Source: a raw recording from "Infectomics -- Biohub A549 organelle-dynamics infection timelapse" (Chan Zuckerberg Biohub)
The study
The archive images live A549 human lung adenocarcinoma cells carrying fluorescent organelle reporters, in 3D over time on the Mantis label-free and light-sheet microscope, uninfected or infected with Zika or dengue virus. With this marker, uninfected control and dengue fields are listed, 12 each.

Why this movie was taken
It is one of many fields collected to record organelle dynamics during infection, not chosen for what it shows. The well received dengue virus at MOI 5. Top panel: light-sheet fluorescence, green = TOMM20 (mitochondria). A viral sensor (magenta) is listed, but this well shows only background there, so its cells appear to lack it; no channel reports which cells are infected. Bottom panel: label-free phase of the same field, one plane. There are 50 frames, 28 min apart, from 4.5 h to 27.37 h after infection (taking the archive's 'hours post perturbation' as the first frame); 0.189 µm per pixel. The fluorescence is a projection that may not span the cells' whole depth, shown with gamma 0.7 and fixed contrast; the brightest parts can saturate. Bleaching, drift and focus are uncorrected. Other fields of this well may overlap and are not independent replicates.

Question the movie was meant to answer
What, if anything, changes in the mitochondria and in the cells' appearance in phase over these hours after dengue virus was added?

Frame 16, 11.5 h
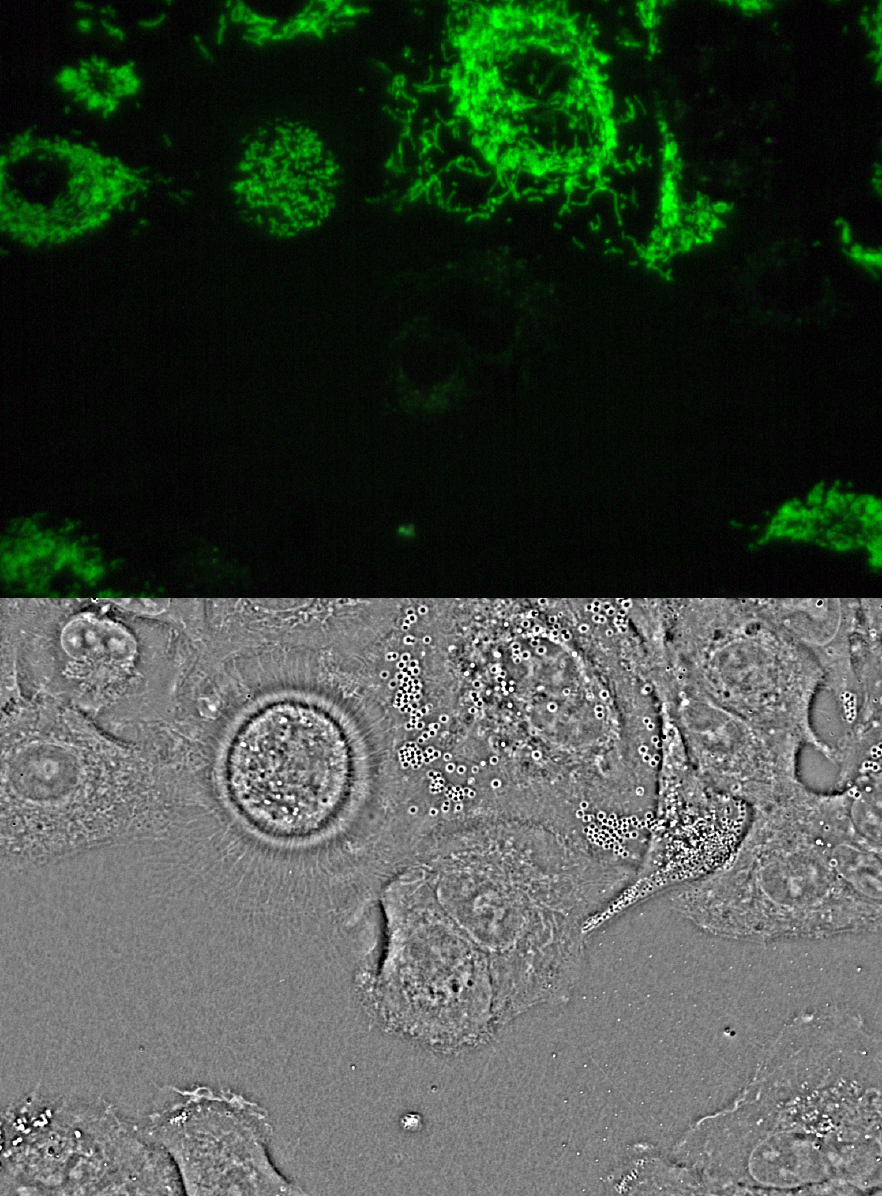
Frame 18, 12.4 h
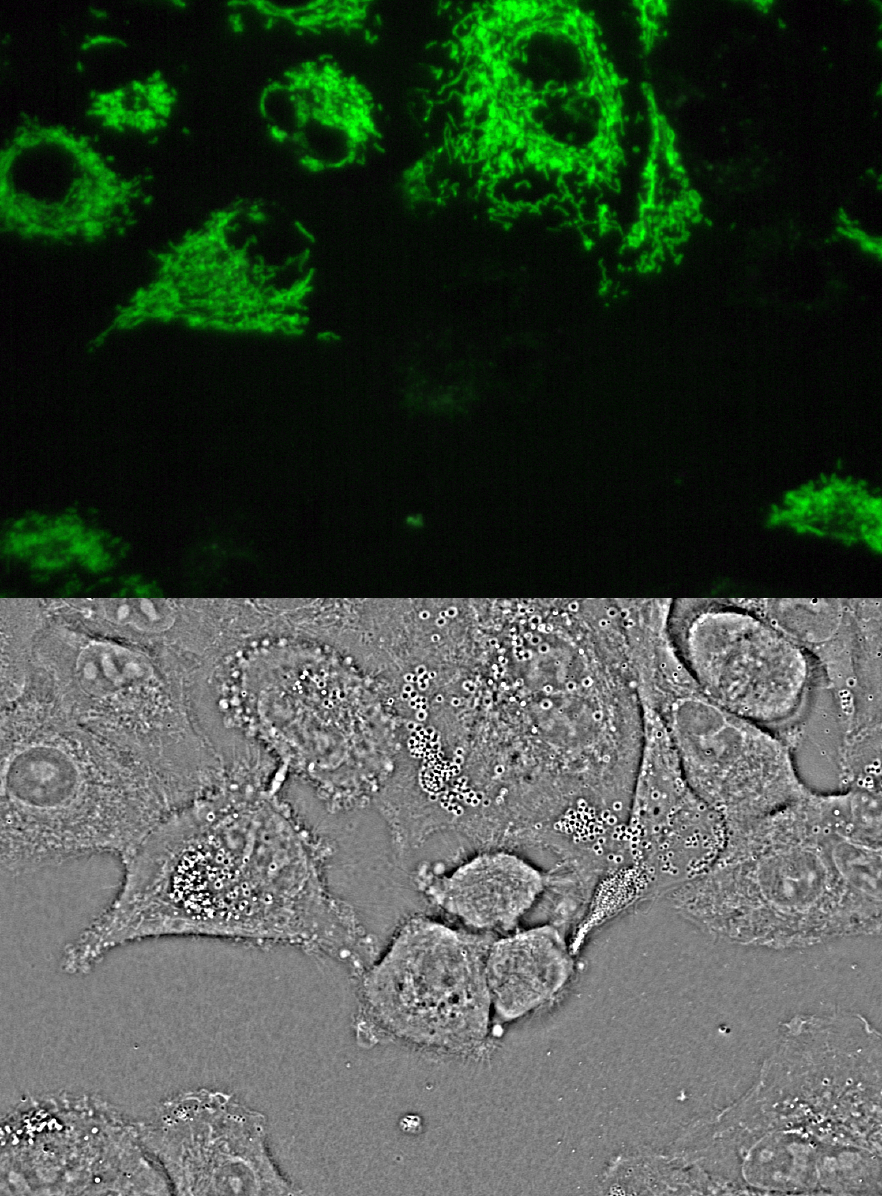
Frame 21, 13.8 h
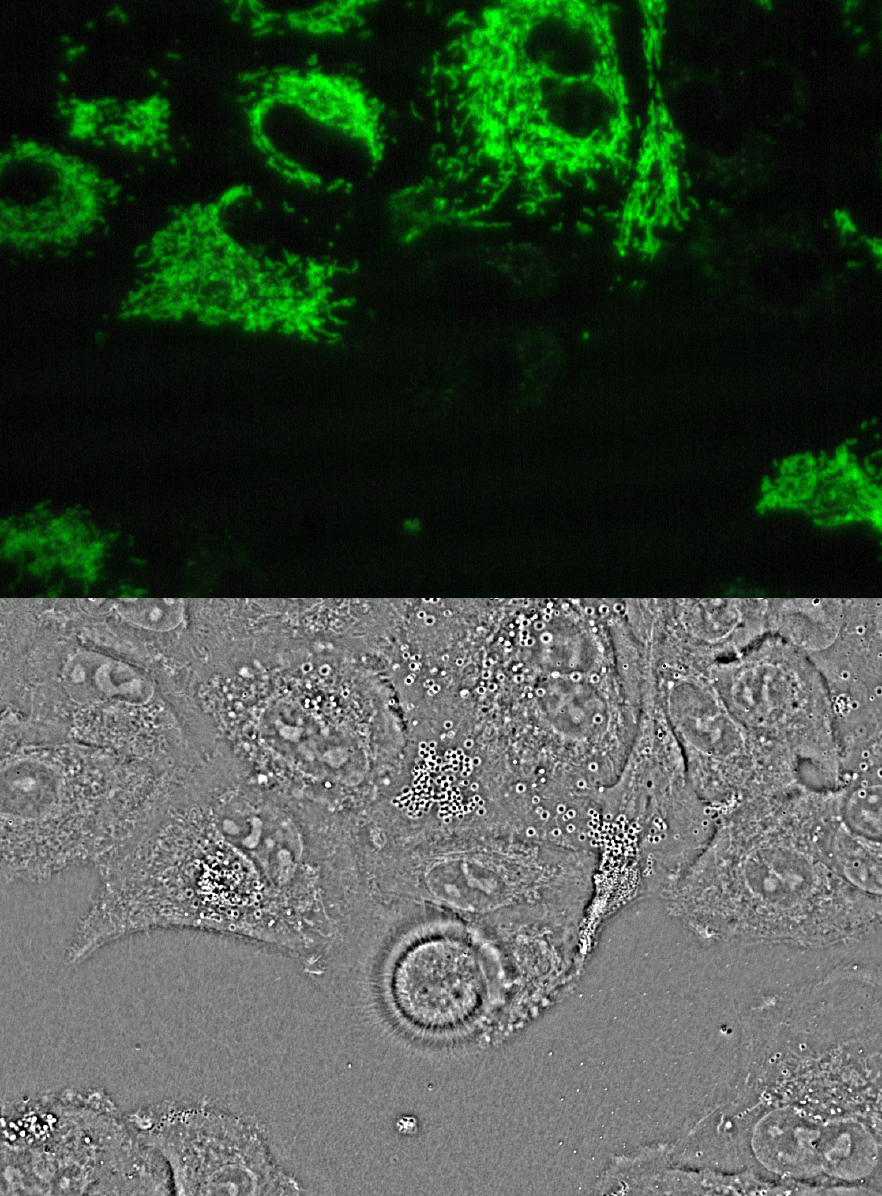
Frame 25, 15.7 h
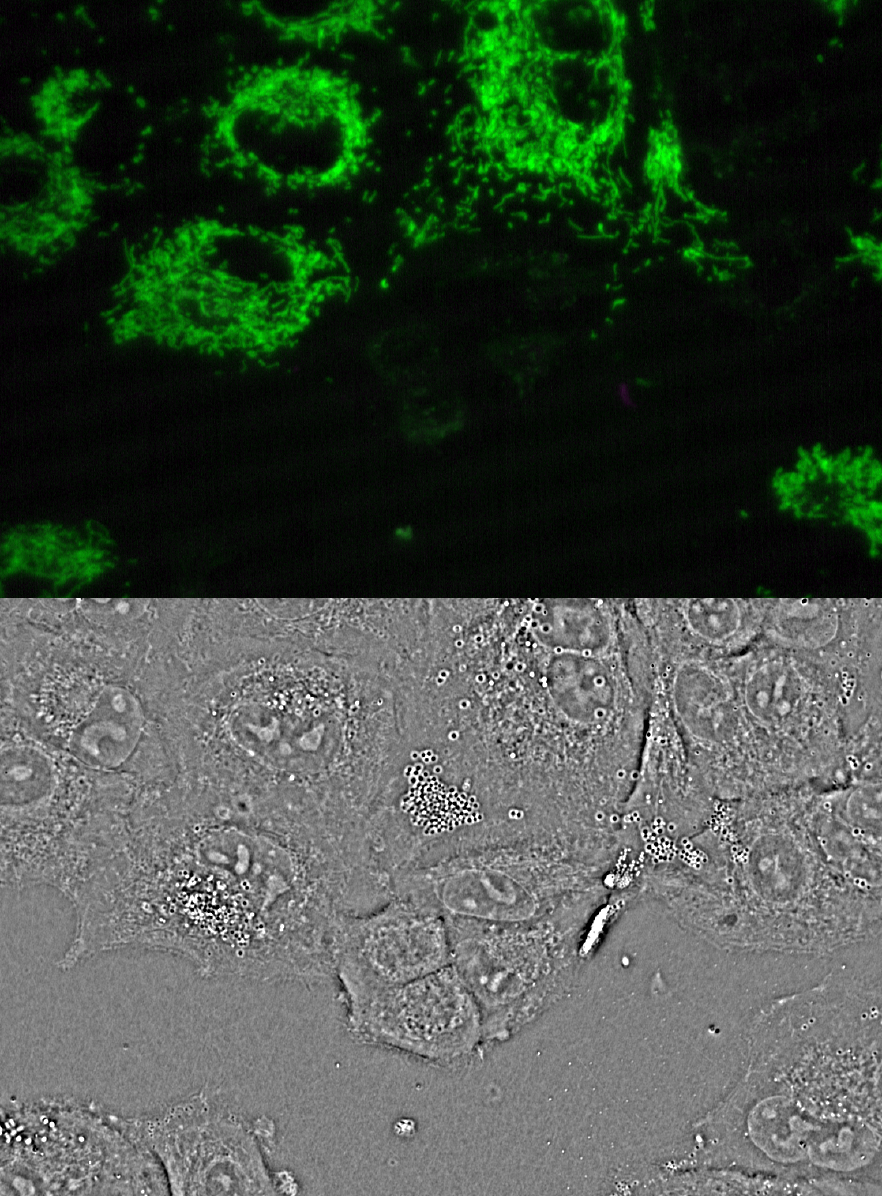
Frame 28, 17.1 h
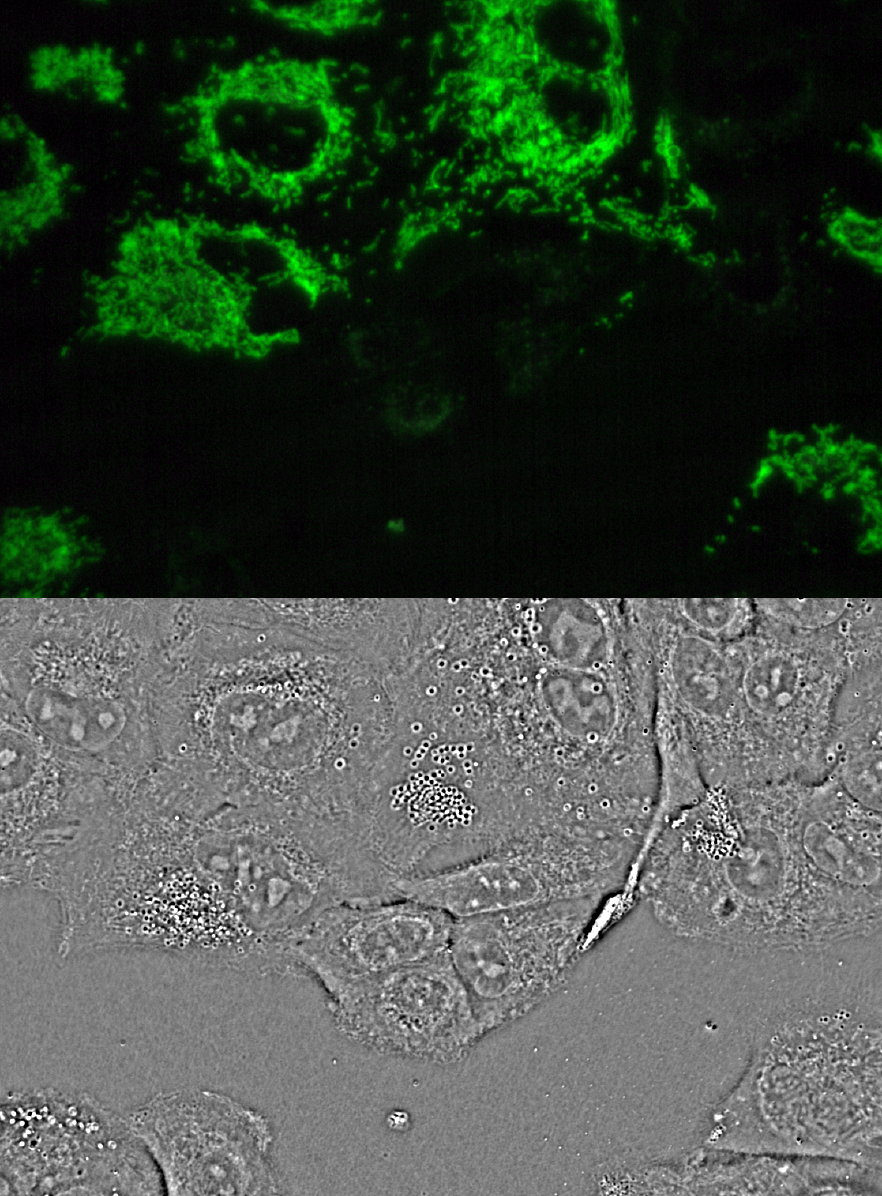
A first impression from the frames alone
Droplet packing and mitochondrial length appear to change together, and reversibly, in one cell. Seen: near 11.5 h the droplets are loosely scattered and the separate mitochondria are long threads. From about 13.8 to 18.5 h the droplets pack into a tight raft while the peripheral mitochondria are shorter, shortest near 18.0 h. Around 19.9-21.3 h the raft loosens and long branched threads return. After about 22 h the droplets regroup as the threads withdraw. The notes record each half separately but do not join them. Established: droplets and mitochondria both use microtubules, and nutrient state can alter droplet dispersal and mitochondrial fusion. Inference: one slow oscillating cause (metabolic state, microtubule organisation or lamella spreading) may set both, without net droplet loss. It is one cell, and spreading or focus could drive both readouts.

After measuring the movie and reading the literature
Droplet packing and mitochondrial length: link not shown
In one cell from a dengue-treated well, a raft of fat-droplet-like granules tightens, loosens and tightens again, but the matching change in mitochondrial length is small, agrees in only two of six successive steps, and is not found across the whole movie or in four other movies.

The cell is large and binucleate, with many phase-dense granules that look like lipid droplets, though no lipid dye confirms it. The first reader proposed that when its droplets pack into a raft its peripheral mitochondria shorten, that both reverse together, and that one slow cause sets both.

What counts most against this comes first. Of six successive steps between periods, two agree, three go the opposite way and in one the packing is flat. Over the whole movie raft solidity and mitochondrial length are unrelated (rho -0.19; median +0.06 over 162 combinations of settings). In four other movies, 0 of 27 tiles show the relation significantly. The proposed causes, metabolism and microtubules, were not measured.

What is seen: the granules pass from a string of clumps to a compact raft, a loose sheet and a compact raft again (solidity 0.64, 0.79, 0.70, 0.66, 0.78). At 11.5 h they are already clumped, not loosely scattered. Mitochondria look threadlike near frames 16 and 36 and short near 30. The direction holds in 15 of 18 segmentation settings, but its size varies widely, neither step is significant at the main setting, and successive lengths are almost uncorrelated, which does not suggest a slow oscillation.

What favours the reader: within frames 16-45 solidity and length correlate at -0.46. Permutation p is 0.010 alone but 0.14 after allowing for the 25 measure pairs. Phase focus or lobe area alone does not remove it; all covariates together leave -0.32 (p=0.10). Other packing measures mostly show nothing in the window.

Could the imaging have produced it? Phase is one plane and fluorescence is a projection, so crowded mitochondria can appear merged or broken and granules can leave the plane. The sensitivity to settings makes this possible for the length change. A global focus or bleaching cause is unlikely, since the rest of the field does not covary with the lobe. The raft itself is too clear to be a display artefact.

My account, an inference, is that ordinary transport and the lobe's changing shape herd the droplets, after a neighbour rounds up for division, while mitochondria fluctuate largely independently. Rafts also occur in an uninfected field, so packing needs no virus. The nearest paper opened, PMC4446796, describes joint dispersal of droplets and mitochondria in starvation; PMC3692517 describes reversible droplet clustering. What is left as new is a temporary inverse relation in one cell: not excluded, not shown.

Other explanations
1. Cell geometry loosely drives both, about 15%. For: footprint vs length falls from +0.48 to +0.29 (p=0.23) with available lobe area removed; the neighbour rounds at 15-17. Against: solidity vs length stays -0.47 with that area removed. The proxy is crude.
2. Imaging and segmentation, about 10%. For: the relation runs from -0.62 to +0.24 with settings and weakens with green sharpness; haze lies beside the raft; a projection can merge or split crowded mitochondria. Against: phase focus explains none of it, and the rest of the field does not covary with the lobe (rho -0.11, p=0.54), so a global focus or bleaching cause is unlikely.
3. Shared metabolic or microtubule state, about 7%. For: the in-window correlation; starvation literature. Against: 3 of 6 steps opposite, no whole-movie relation, 0 of 4 movies. Not measured here.
4. Dengue effect, under 5%. For: dengue is reported to impair mitochondrial fusion (abstract). Against: infection of this cell is unknown, the change reverses, and rafts occur in an uninfected field.

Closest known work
Nearest opened: PMC4446796 (passages): in starved cells droplets AND mitochondria disperse to the periphery on detyrosinated microtubules, AMPK-dependent. Same: the two organelles reorganise together. Differs: imposed starvation, populations, position and contact rather than a reversible length change in one unperturbed cell.
PMC3692517 (opened, passages): live imaging of droplet clusters breaking up; dispersion is microtubule-dependent and reaggregation needs moesin. Same: reversible packing. Differs: perilipin-1-expressing lines with drug stimulation; nothing on mitochondria in the passages read.
PMC8157282 (opened, passages): HeLa mitochondrial length and droplet amount vary with fatty-acid supply and DRP1. Differs: amount, not packing.
PMC4696832 (abstract only): dengue protease cleaves mitofusins. PMC2760139 (abstract only): dengue capsid accumulates on droplets. Neither links packing to length.
Left as new: only the unproven in-window inverse relation in this one cell; raft packing and loosening themselves are of a known kind.

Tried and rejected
Packing measured as nearest-neighbour distance, neighbour count, dense fraction, cluster fraction, radius of gyration, footprint, compactness and solidity against several length measures; solidity came after the first ones failed.
Results that go AGAINST my reading: solidity vs length in the window (-0.31 to -0.46 for four of the five length measures, -0.20 for the fifth); footprint vs length in 14-42 (+0.52, p=0.03) and high-pass-filtered solidity there (-0.39, p=0.03); texture radius of gyration vs median length, +0.36 (p=0.04); first differences of cluster fraction, -0.39 (p=0.04); single tiles at -0.63 (main movie) and -0.60 (uninfected B1 000000) in the earlier overlapping-tile test.
Results of the opposite sign: dense fraction vs length +0.27 (p=0.04) in the window at the 15/100 setting; compactness vs share of pieces over 4 µm +0.38; smoothed solidity -0.57 is not significant (p=0.23). Circular-shift p cannot go below about 0.03 for 30 frames.
Caveats: packed droplet centres merge in the spot detector; after frame 43 scattered granules and debris widen compactness and radius of gyration. Lags -6 to +6: no peak shared by packing measures. 'Without net droplet loss' is untestable: counts in the box move with ROI and plane (106 in 26-33, 139 in 34-38, 82 in 43-50).

